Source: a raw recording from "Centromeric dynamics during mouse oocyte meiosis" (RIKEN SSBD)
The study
The collection holds confocal time-lapses of mouse oocytes in meiosis, made to follow SUMO, PIAS ligases, Sgo2 and PP2A at centromeres, and centromeric cohesion.

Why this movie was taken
It is one of several recordings of oocytes expressing PP2A-B56-mNeonGreen, a fluorescent fusion to the B56 form of the phosphatase PP2A (green). H2B-mCherry marks chromosomes (magenta). No drug, mutation or other treatment is stated. It shows one field 30 µm wide, 0.068 µm per pixel, with 234 frames about 4.3 min apart, from 0 to 1002 min. Time zero is the first frame; the meiotic stage there is not recorded. Each frame is a maximum projection of 10 planes 2.7 µm apart, so depth is lost and objects at different heights can overlap. Frames are smoothed, with gamma 0.8 and one fixed contrast per channel for the whole movie; a weak channel may show mostly background. Bleaching is uncorrected. Jumps of the whole field are probably the microscope re-centring on the chromosomes. The recording was not chosen for what it shows and may be uneventful.

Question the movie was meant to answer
Where is PP2A-B56 relative to the chromosomes during oocyte meiosis, and do its location and level change over time?

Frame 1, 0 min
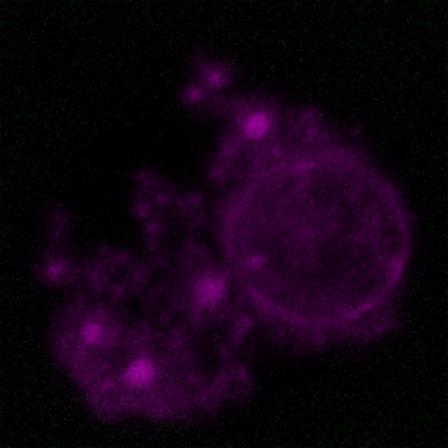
The oocyte is in prophase I arrest with its germinal vesicle (nucleus) still intact, or only just resuming meiosis. H2B-mCherry shows decondensed chromatin rather than separate chromosomes. Much of it forms a shell about 12-13 µm across around a dark interior, almost certainly the large nucleolus, as in the surrounded-nucleolus configuration of fully grown, competent oocytes. The rest lies in diffuse patches, probably near the unlabelled nuclear envelope. The compact bright foci are probably chromocentres, where the pericentromeric heterochromatin of several mouse chromosomes clusters.

In meiosis I, this chromatin normally condenses into 20 bivalents, which align on a spindle before separase cuts arm cohesin and homologues separate. Sister centromeres must stay joined until meiosis II. In other work, Sgo2 recruits PP2A-B56 to centromeres, where it keeps the cohesin subunit Rec8 dephosphorylated and so resistant to separase. B56 also acts at kinetochores, opposing Aurora kinases to stabilise microtubule attachments.

The movie asks when and where PP2A-B56 joins the chromosomes. For now, PP2A-B56-mNeonGreen shows no enrichment on the chromatin or the chromocentres. Its signal is very weak, but the whole germinal vesicle is darker than the surrounding cytoplasm, so the fusion is mainly cytoplasmic and excluded from the nucleus. This reports the fusion only and does not show that endogenous PP2A is absent.

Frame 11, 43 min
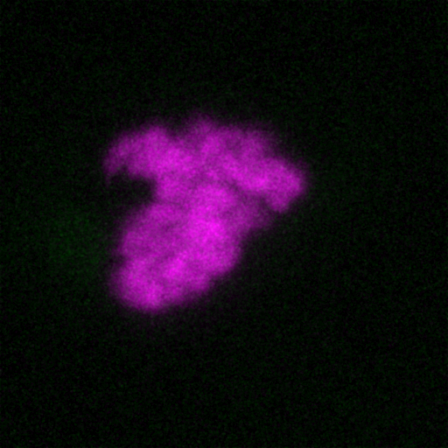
The oocyte resumes meiosis: germinal vesicle breakdown most likely falls between 22 and 30 min, presumably driven by CDK1-cyclin B. Chromatin changes little until 17 min, and PP2A-B56 stays out of the nucleus. At 22 min the shell around the nucleolus is angular and PP2A-B56 has entered: a sharp-edged nuclear pool more than 20 µm across now exceeds the cytoplasm, and the nucleolus is brightest of all. Leakage through an opening envelope should only equalise nucleus and cytoplasm, so import or retention inside the nucleus just before breakdown is the better reading. The pool is still present at 26 min, when its bright nucleolar part has shrunk from about 10 to 5 µm.

By 30 min the nucleolus has disassembled, its shell has collapsed, and PP2A-B56 has faded, probably diluted into the cytoplasm. The chromatin then draws together from about 25 to 14 µm across by 43 min. H2B-mCherry brightens sharply, as expected from condensation and crowding, though extra H2B loading could contribute. Bivalents are not yet resolvable, and PP2A-B56 shows no centromeric foci. From 39 min a weak rounded patch of it lies about 9 µm from the centre of the chromatin; its identity is unknown.

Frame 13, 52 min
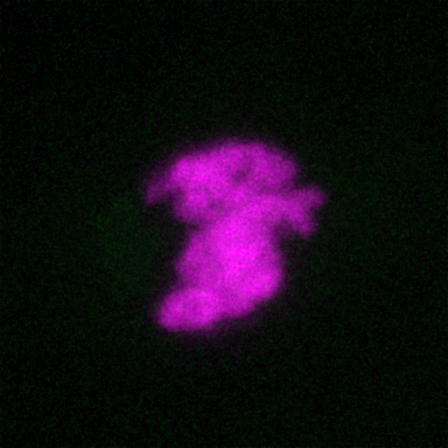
The oocyte is in early prometaphase I and still condensing its chromosomes. The chromatin mass narrows only slightly, from about 13.5 to 12 µm, so the rapid gathering after nuclear breakdown has slowed. H2B-mCherry keeps brightening, and smoother, thicker lobes and a short forked projection replace the ragged edge. These are probably bivalents shortening under condensin activity, but they overlap too much in projection to be counted. The lobes also shift relative to one another: a cleft deepens at 47 min and has partly closed by 52 min. Growing microtubules may already be pushing and rotating the chromosomes, though no spindle marker can confirm this.

PP2A-B56 still forms no centromeric foci. The faint haze beside the chromatin recurs in all three frames and shifts with it, so it is probably a real pool rather than noise. It looks more spread out and weaker by 52 min, as a dispersing nucleolar remnant might, although an early microtubule-organising region is another possibility.

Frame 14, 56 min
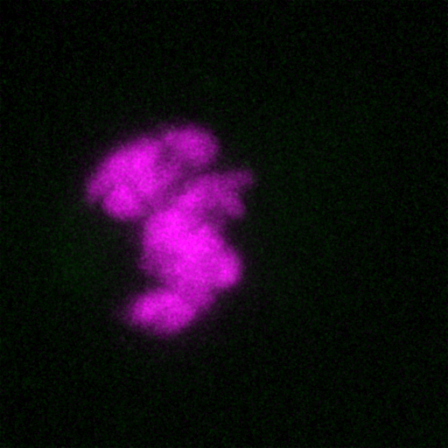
Prometaphase I continues, and the chromosomes are now separating into distinct clusters rather than drawing closer together. The chromatin lengthens from about 13 to 14.5 µm. The cap at one end splits into two rounded lobes, and a cleft opens between it and the forked projection. Relative to the lobe at the opposite end, the cap shifts sideways by 2-3 µm in about 4 min. Drift or re-centring would move everything together, so the mass must be deforming or turning, which in projection can also expose gaps that were hidden. Probably bivalents are shortening and losing contact with their neighbours, while young microtubules or cytoplasmic actin pull on them; neither is labelled. Each lobe probably still holds several bivalents.

PP2A-B56 again shows no centromeric foci. Its faint side patch persists on the same side, about 7 µm from the centre of the chromatin, and is no weaker than at 52 min, so it is not simply dispersing. Because the whole field also shifts, its staying beside the chromatin does not show that it is attached to it.

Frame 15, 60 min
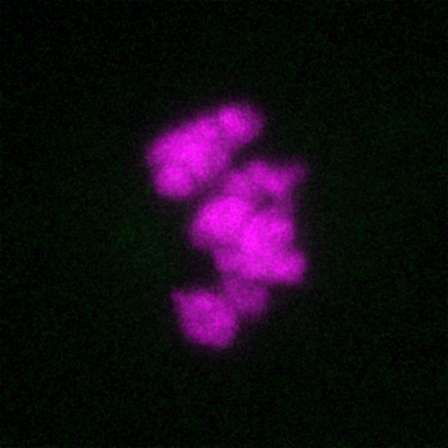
Prometaphase I chromosomes continue to individualise and spread apart. The chromatin lengthens from about 14.5 to 16.5 µm as the cap and the opposite end lobe move roughly 2 µm farther apart. The central mass resolves into two lobes, a dark gap opens beneath the forked projection, and a dimmer segment now bridges to the end lobe. The whole array also shifts by about 3-4 µm, probably from drift or re-centring, but that cannot create these relative movements. Rotation in projection could exaggerate the lengthening.

In other work on mouse oocytes, growing microtubules carry bivalents outward over a ball-like early spindle. Similar pushing, together with condensation, probably separates these clusters, though no spindle is labelled here.

PP2A-B56 still shows no centromeric foci. Its faint patch stays on the same side, about 7 µm from the centre of the chromatin, but is weaker. Since it keeps this place while the field shifts, it belongs to the oocyte; whether it is bound to the chromosomes or to the forming spindle cannot be told.

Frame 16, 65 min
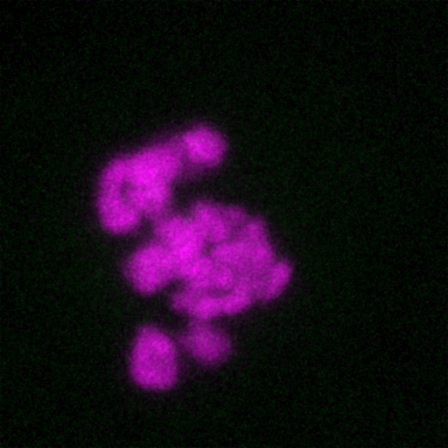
Prometaphase I chromosomes spread further, now widening as well as lengthening. After allowing for a shared shift of about 3-4 µm, probably drift or re-centring, the central cluster opens from about 8 to 11 µm across. Its H2B-mCherry dims as gaps and ridges appear within it, as expected if bivalents overlap less. Bleaching alone would not create gaps. The whole array lengthens more modestly, from about 16.5 to 18 µm. A rounded lobe of the cap pulls away from its neighbours but keeps a dim bridge, and the end lobe and the dimmer segment become almost separate bodies.

Microtubules are probably pushing bivalents outward while condensation loosens their contacts, although rotation could also expose gaps. The dark hole in the cap could be a ring bivalent with two chiasmata or several bivalents arranged around a space.

PP2A-B56 forms no visible centromeric foci, and its faint side haze is no longer distinguishable from background; it may have dispersed or left the imaged planes.

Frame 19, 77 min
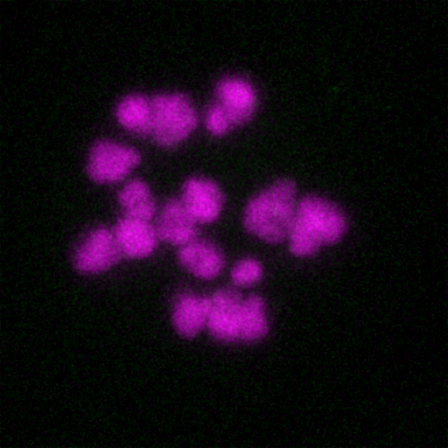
Prometaphase I reaches the point where the bivalents individualise. The clusters that touched at 65 min become roughly fifteen distinguishable bodies, most 2-3.5 µm across. With 20 bivalents expected, many are probably single, while the larger bodies still hold or hide more than one.

The central cluster breaks up first, by 69 min, with a body separating on one side. Contacts then thin, and by 77 min that body has two main parts and the cap has split apart. The array widens from about 13 to 18 µm while its length stays near 18 µm, so chromosomes spread laterally rather than simply drifting. Condensation and microtubule pushing over a ball-like early spindle probably drive this, though rotation could contribute. There is no sign of alignment yet.

The cap's hole opens into a space between separate bodies, so it was probably a gap among bivalents rather than one ring bivalent.

PP2A-B56 still shows no centromeric foci, even though crowding now hides less of each chromosome; weak expression remains possible.

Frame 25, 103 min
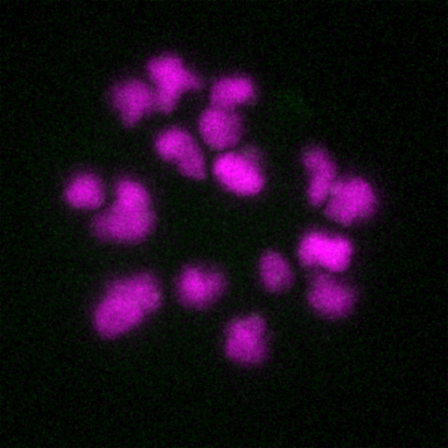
Prometaphase I bivalents are moving outward from the centre, turning a scattered array into a loose ring around a nearly chromosome-free core. The central cluster disperses first: its bodies join neighbours at the periphery by 86-90 min, while the bodies farthest from the cap separate. Later change is slower. The cap loosens and extends inward toward one bright body that never reached the rim, while the array grows from about 18 to 21 µm across.

In other work on mouse oocytes, chromosomes move along the surface of the forming spindle to the rim of its future equator, a "prometaphase belt" (PMC12457643). This is probably that belt seen roughly end-on: a full shell would also place bivalents over the centre. Microtubules probably drive it, though the spindle is unlabelled. About sixteen bodies are distinguishable, several now notched or bilobed, as further-condensed or reoriented bivalents would be.

PP2A-B56 shows no centromeric foci at first. At 98-103 min very faint points begin to stand out on some bivalents, only just above noise, perhaps the start of binding at centromeres. A barely visible patch just outside the ring recurs from about 90 min, but its identity is unknown.

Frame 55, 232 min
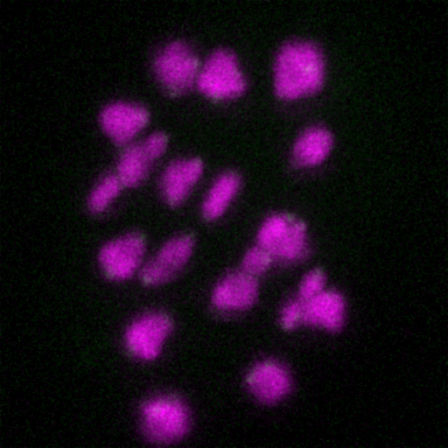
The oocyte is still in prometaphase I, and the PP2A-B56-mNeonGreen points on its bivalents strengthen into centromere-like foci. They are faint but recurrent by 107-125 min, clear on several bivalents by 133-142 min, and on many by 210-232 min. They sit at bivalent edges and tips, with some elongated bivalents marked at both ends, as expected for telocentric mouse homologues pulled toward opposite poles. Sgo2 or kinetochore BubR1 could be recruiting the phosphatase. The surrounding cytoplasm does not brighten while the foci do, so rising fusion expression alone is a poor explanation.

Bodies occupy the ring's centre from about 142 min, so the end-on belt was either short-lived or has tilted, and that reading is now less secure. The array reshapes from about 21 µm across to about 27 by 17 µm, with close to twenty bodies, consistent with 20 mostly separate bivalents. By 232 min several elongated bivalents share a similar tilt, so microtubule attachments are probably beginning to orient and stretch them along a common spindle axis. No metaphase plate has formed and no homologues have visibly separated.

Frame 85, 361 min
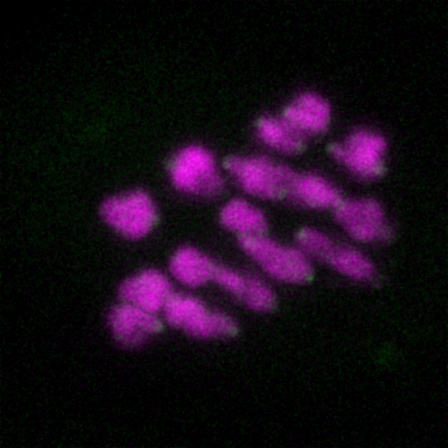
Bivalents biorient and congress into a loose plate, supporting the earlier inference of a common spindle axis. Elongated bivalents become nearly parallel by 297 min, while unaligned chromosomes remain spread over about 21 µm along that axis. By 318 min most have gathered into a broad band, probably through kinetochore capture and motor-driven congression. Their shared axis turns by about 90° overall, fastest between 318 and 340 min, then holds; spindle rotation or whole-oocyte rolling could explain this. One or two bivalents still lag on one side at 361 min, the rest remain staggered, and no homologues separate.

PP2A-B56 foci become clearer and now often cap opposite ends of stretched bivalents, placing the phosphatase at centromeres under probable poleward tension. Its signal on the chromosomes rises about 2.5-fold from 232 to 361 min while the nearby cytoplasm stays level or dims slightly, so growing recruitment fits better than rising expression. Two barely visible patches flank the plate about 25 µm apart along the bivalent axis, as spindle poles would; without a spindle marker, that remains a guess.

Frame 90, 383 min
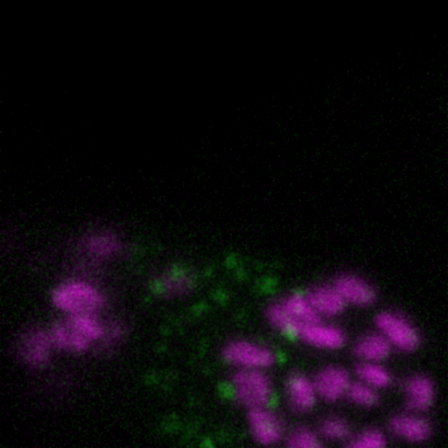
The oocyte enters anaphase I. The plate is intact at 370 min. By 374 min shorter, more numerous bodies fill it, as expected once separase cuts arm cohesin and chiasmata release. By 378 min two groups lie about 16 µm apart, with roughly seventeen bodies, probably dyads, resolvable in one. Centromeric protection presumably keeps their sister chromatids paired. Mouse oocytes can enter anaphase with some bivalents misaligned, as here. At under six hours after nuclear breakdown this is rather early, and extra B56 stabilising attachments is one untested explanation.

PP2A-B56 stays on the dyads as they part: at 378 min its foci are slightly dimmer than in the 370-min plate but about as numerous. Some phosphatase therefore outlasts chiasma release, as protection of centromeric Rec8 would require. At 383 min a second pool appears: many brighter PP2A-B56 patches fill the space between the groups, mostly off chromatin, where the spindle midzone should lie. In other work, a KIF4A-PP2A-B56 complex regulates the anaphase central spindle (PMC7108865), so this is probably midzone, though no spindle is labelled. The field and probably focus have shifted and one group is blurred, so foci on the dyads cannot be compared at 383 min. Polar body extrusion is not yet established.

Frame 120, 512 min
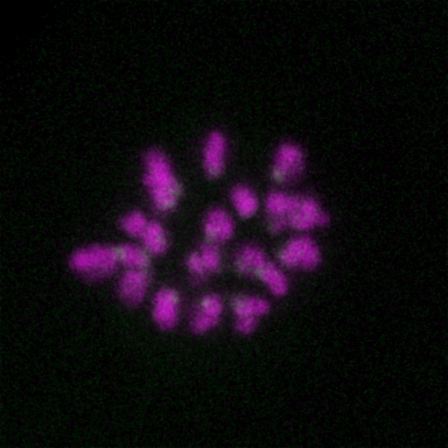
The oocyte completes telophase I, and the retained chromosome set passes straight into prometaphase II without rebuilding a nucleus. Patches of PP2A-B56 fill a broad zone between the sets at 387 min, appear as a thin line at 391 min, and shrink by 404-421 min to an intensely bright, H2B-free body 6-7 µm across at the cytoplasm's edge. This is probably the spindle midzone compacting into a midbody, so a polar body has probably been cut off, although its chromatin is out of view. The body lies about 15 µm from the retained chromatin until 426 min and nearer later, looks like a hollow ring or shell at 456-464 min, and is last traced at 469 min, probably leaving view. Mouse meiotic midbodies have a ring and cap (PMC10654508), which such a shape could represent.

The retained set compacts to about 9-10 µm by 404 min, loosens from 426 min, then spreads fastest around 447-469 min into about 17-19 bodies, close to the 20 dyads expected. Several are V- or Y-shaped, as when arm cohesion is lost but sister centromeres stay joined.

Faint PP2A-B56 foci remain on the chromatin at 391-400 min, several on its outer side, and are undetectable at 408-434 min. They return weakly from 439-456 min and clearly by 477-512 min. In other work, most Sgo2 leaves pericentromeres at meiosis I exit and is recruited again later (PMC12436617), which fits, although crowding could hide foci. By 512 min many foci face inward, suggesting a spindle seen roughly end-on.

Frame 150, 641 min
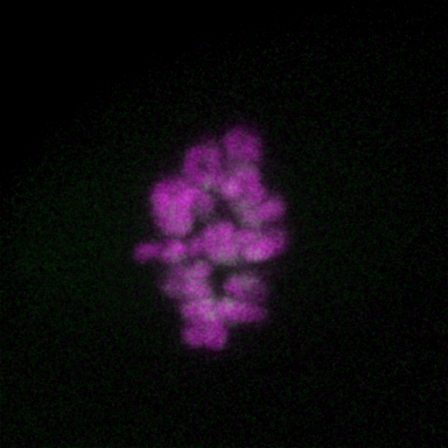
The oocyte moves from prometaphase II to a metaphase II-like plate. By 533 min the dyads form an open rosette about 16 µm across, with roughly 20 bodies and PP2A-B56 on many inward-facing tips. This matches the expected 20 dyads and strengthens the end-on reading of centromeres drawn inward with arms outward. From 555 min the array turns towards side view, and by 598 min it is a band about 14 by 9 µm with many chromosomes lying parallel across it. The band's length nearly matches the rosette's diameter, so rotation of the spindle or oocyte explains much of the change; narrowing after a ragged 576-min stage suggests congression too. The plate stays uneven and looks slightly looser at 641 min, perhaps from tilt.

PP2A-B56 accumulates on the chromosomes: its signal over them roughly doubles between 512 and 641 min, while H2B-mCherry rises only slightly and the nearby cytoplasm stays level. Bright patches lie mainly within the plate, as expected for centromeres near the equator, and a weaker signal spreads over the rest of the dyads. Recruitment fits better than rising expression, though overlap in the side view adds to the increase. Sister chromatids do not visibly separate, as expected if cytostatic factor (Emi2) is restraining APC/C, but arrest is not yet established.

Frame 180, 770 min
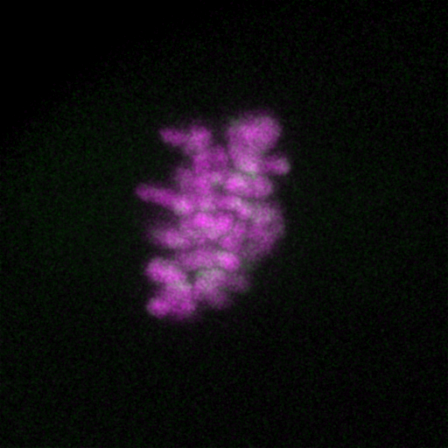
The oocyte holds a metaphase II-like plate, now with better evidence of arrest. For about 170 min since 598 min the dyads have stayed in one band without segregating, whereas the meiosis I plate divided within about an hour of gathering. Emi2 inhibition of APC/C probably keeps separase inactive. In Xenopus, PP2A-B56 also stabilises Emi2, but this movie cannot test that.

The plate is dynamic but makes no net progress: it is narrowest around 666-675 min, loosens by 705-727 min, and measures about 14 by 9 µm at 770 min, close to its size at 641 min. Individual dyads shift and their arms protrude on both sides, as expected when microtubules hold centromeres near the equator while arms move more freely, although tilt contributes.

PP2A-B56 keeps rising, by about half over the dyads since 641 min and faster than H2B-mCherry, with the cytoplasm nearly level. This is more consistent with continued recruitment than with expression alone. It need not mean that cohesin is better protected: in other work, pericentromeric cohesin is not robustly protected in metaphase II (PMC12436617). H2B-positive material enters the field's edge at 658-662 and 727-731 min, about 14-18 µm from the plate's centre. It carries almost no PP2A-B56, so the plate's signal is not spill-over from H2B-mCherry; it could be polar-body chromatin or another cell's.

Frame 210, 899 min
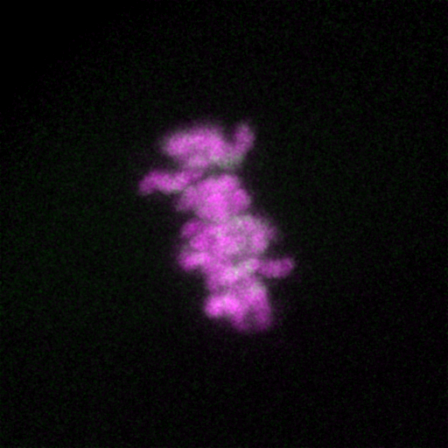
The oocyte remains in a metaphase II-like arrest, and its plate is now narrower. Around 791 min the dyads are still loosely packed, with dark gaps between some of them. The main band narrows from about 10 µm at 791 min to 8 µm by 813 min and about 6 µm by 838-847 min, while its length stays near 13-14 µm. It loosens again to 8-9 µm around 864-882 min and is about 7.5 µm wide at 899 min. Better centring of dyads by balanced kinetochore pulling could explain the narrowing, but so could the spindle turning until its plate is seen edge-on. The plate also tilts by about 10-15° after 834 min, so turning is plausible and the earlier looseness may have been partly tilt.

Single dyad arms still project from both faces, and no sister sets separate. About 300 min without segregation strengthens the case for cytostatic arrest, though Emi2 is not observed here.

PP2A-B56 continues to rise over the dyads, by roughly 30% since 770 min, slightly more than H2B-mCherry, so loss of phosphatase is not supported. Its brighter patches lie within the plate, but the signal now covers most of it and separate foci are harder to pick out, partly because the narrow plate stacks its dyads in projection.

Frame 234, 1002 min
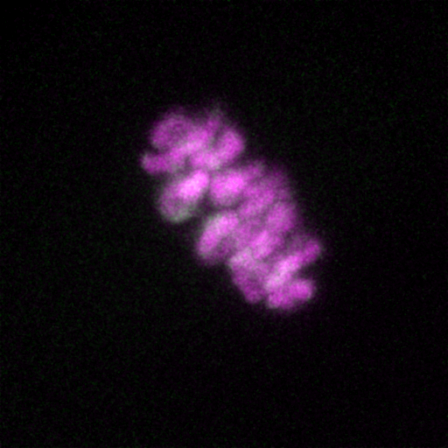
The oocyte remains in metaphase II-like arrest to the end of the recording: about 400 min after the plate formed, the dyads have not segregated into two sets. The plate narrows to about 5 µm by 924-933 min, then broadens to about 7-8 µm, while its length stays near 14-15 µm. It also turns by roughly another 20°, so spindle rotation could explain part of this. From 950 min, dyads appear as parallel rods across the plate, probably with arms extended along the spindle axis. Slightly staggered pairs of rods are not enough to show sister separation.

PP2A-B56 stays high on the dyads and levels off after about 930 min, with brighter patches mostly within the plate. At 1002 min one body on one face carries PP2A-B56 at its outer end, as a dyad whose centromere is off the equator might; overlap could mimic this.

Overall, PP2A-B56 is excluded from the germinal vesicle, enters it at breakdown, and forms centromere-like foci in prometaphase I that strengthen to metaphase I. It persists on dyads into anaphase I, moves partly to the probable midzone and midbody, is lost from compact telophase chromatin, and then builds up through meiosis II to well above its metaphase I level. A steady cytoplasm argues for recruitment, though bleaching, overlap and depth remain uncorrected.

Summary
The oocyte starts in prophase I arrest, with chromatin surrounding its nucleolus (0 min). The germinal vesicle breaks down at about 22-30 min. Chromatin then gathers, condenses and separates into bodies, many of them probably single bivalents, by 77 min. The bivalents spread and begin to share an axis by 232 min. They congress into a loose plate by 318-361 min, presumably through kinetochore-microtubule attachment; no spindle is labelled.

Anaphase I begins at about 374 min, and two groups are well apart by 378 min. A probable midzone rich in PP2A-B56 forms between them (383-387 min) and compacts into a probable midbody. One retained set goes directly into prometaphase II without rebuilding a nucleus. It spreads into nearly 20 dyads by 512 min and forms a metaphase II-like plate by 598 min. The plate turns and changes width but never segregates through 1002 min, consistent with cytostatic arrest.

In other work, Sgo2-recruited PP2A-B56 protects centromeric Rec8. Dyads that stay paired after anaphase I fit such protection, but this movie does not test it, and robust protection in metaphase II is disputed (PMC12436617).

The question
The movie largely answers the question for this fusion. PP2A-B56 is excluded from the germinal vesicle until 17 min, fills it at 22-26 min, then disperses. Faint centromere-like foci appear from about 100 min, are clear on several bivalents by 133-142 min and on many by 232 min, and by 297-361 min often cap opposite ends. They persist on separating dyads (378 min), fade on compact telophase chromatin (absent at 408-434 min), and return from about 439-456 min, on many inward-facing tips by 512 min. In the metaphase II-like plate PP2A-B56 forms bright patches and a diffuse signal over the dyads. No centromere marker confirms the location.

Level changes too. The chromosomal signal rises about 2.5-fold from 232 to 361 min, falls at meiosis I exit, then climbs from about 490 to 930 min to roughly four times its metaphase I value before levelling off. Nearby cytoplasm does not rise with it, and stray H2B-positive chromatin at the field's edge carries almost none, so neither rising expression nor spill-over readily explains it. Overlap, depth and bleaching are uncorrected, so these are approximate display values.

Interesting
1. Anaphase I begins under six hours after nuclear breakdown, with one or two bivalents still misaligned. Two sibling oocytes expressing the same fusion take about 6.5 and 7 hours. Excess B56 might stabilise attachments and satisfy the checkpoint early, but the spread among siblings could be ordinary variation. Compare uninjected, low- and high-dose oocytes and a B56 mutant unable to bind its partners, with Mad2 imaging.

2. PP2A-B56 patches fill the space between the separating groups (383-387 min), then shrink to a very bright, H2B-free body 6-7 µm across that looks hollow by 456-464 min. The same sequence occurs in the two sibling oocytes, so a midzone-to-midbody pool is likely and debris unlikely. It may act in cytokinesis, as a KIF4A-PP2A-B56 complex does at the anaphase central spindle (PMC7108865). Co-image tubulin, a midbody marker and the membrane, with mNeonGreen alone as control.

3. PP2A-B56 is kept out of the nucleus until 17 min, then exceeds the cytoplasm inside it, most strongly in the nucleolus, at 22-26 min. Leakage alone should not exceed the cytoplasm, so the fusion may be imported or retained just before breakdown. Sibling oocytes show a similar nuclear flash, so confidence is moderate. Image every 30 s with a nucleolar marker, a nuclear-envelope permeability dye and mNeonGreen alone.

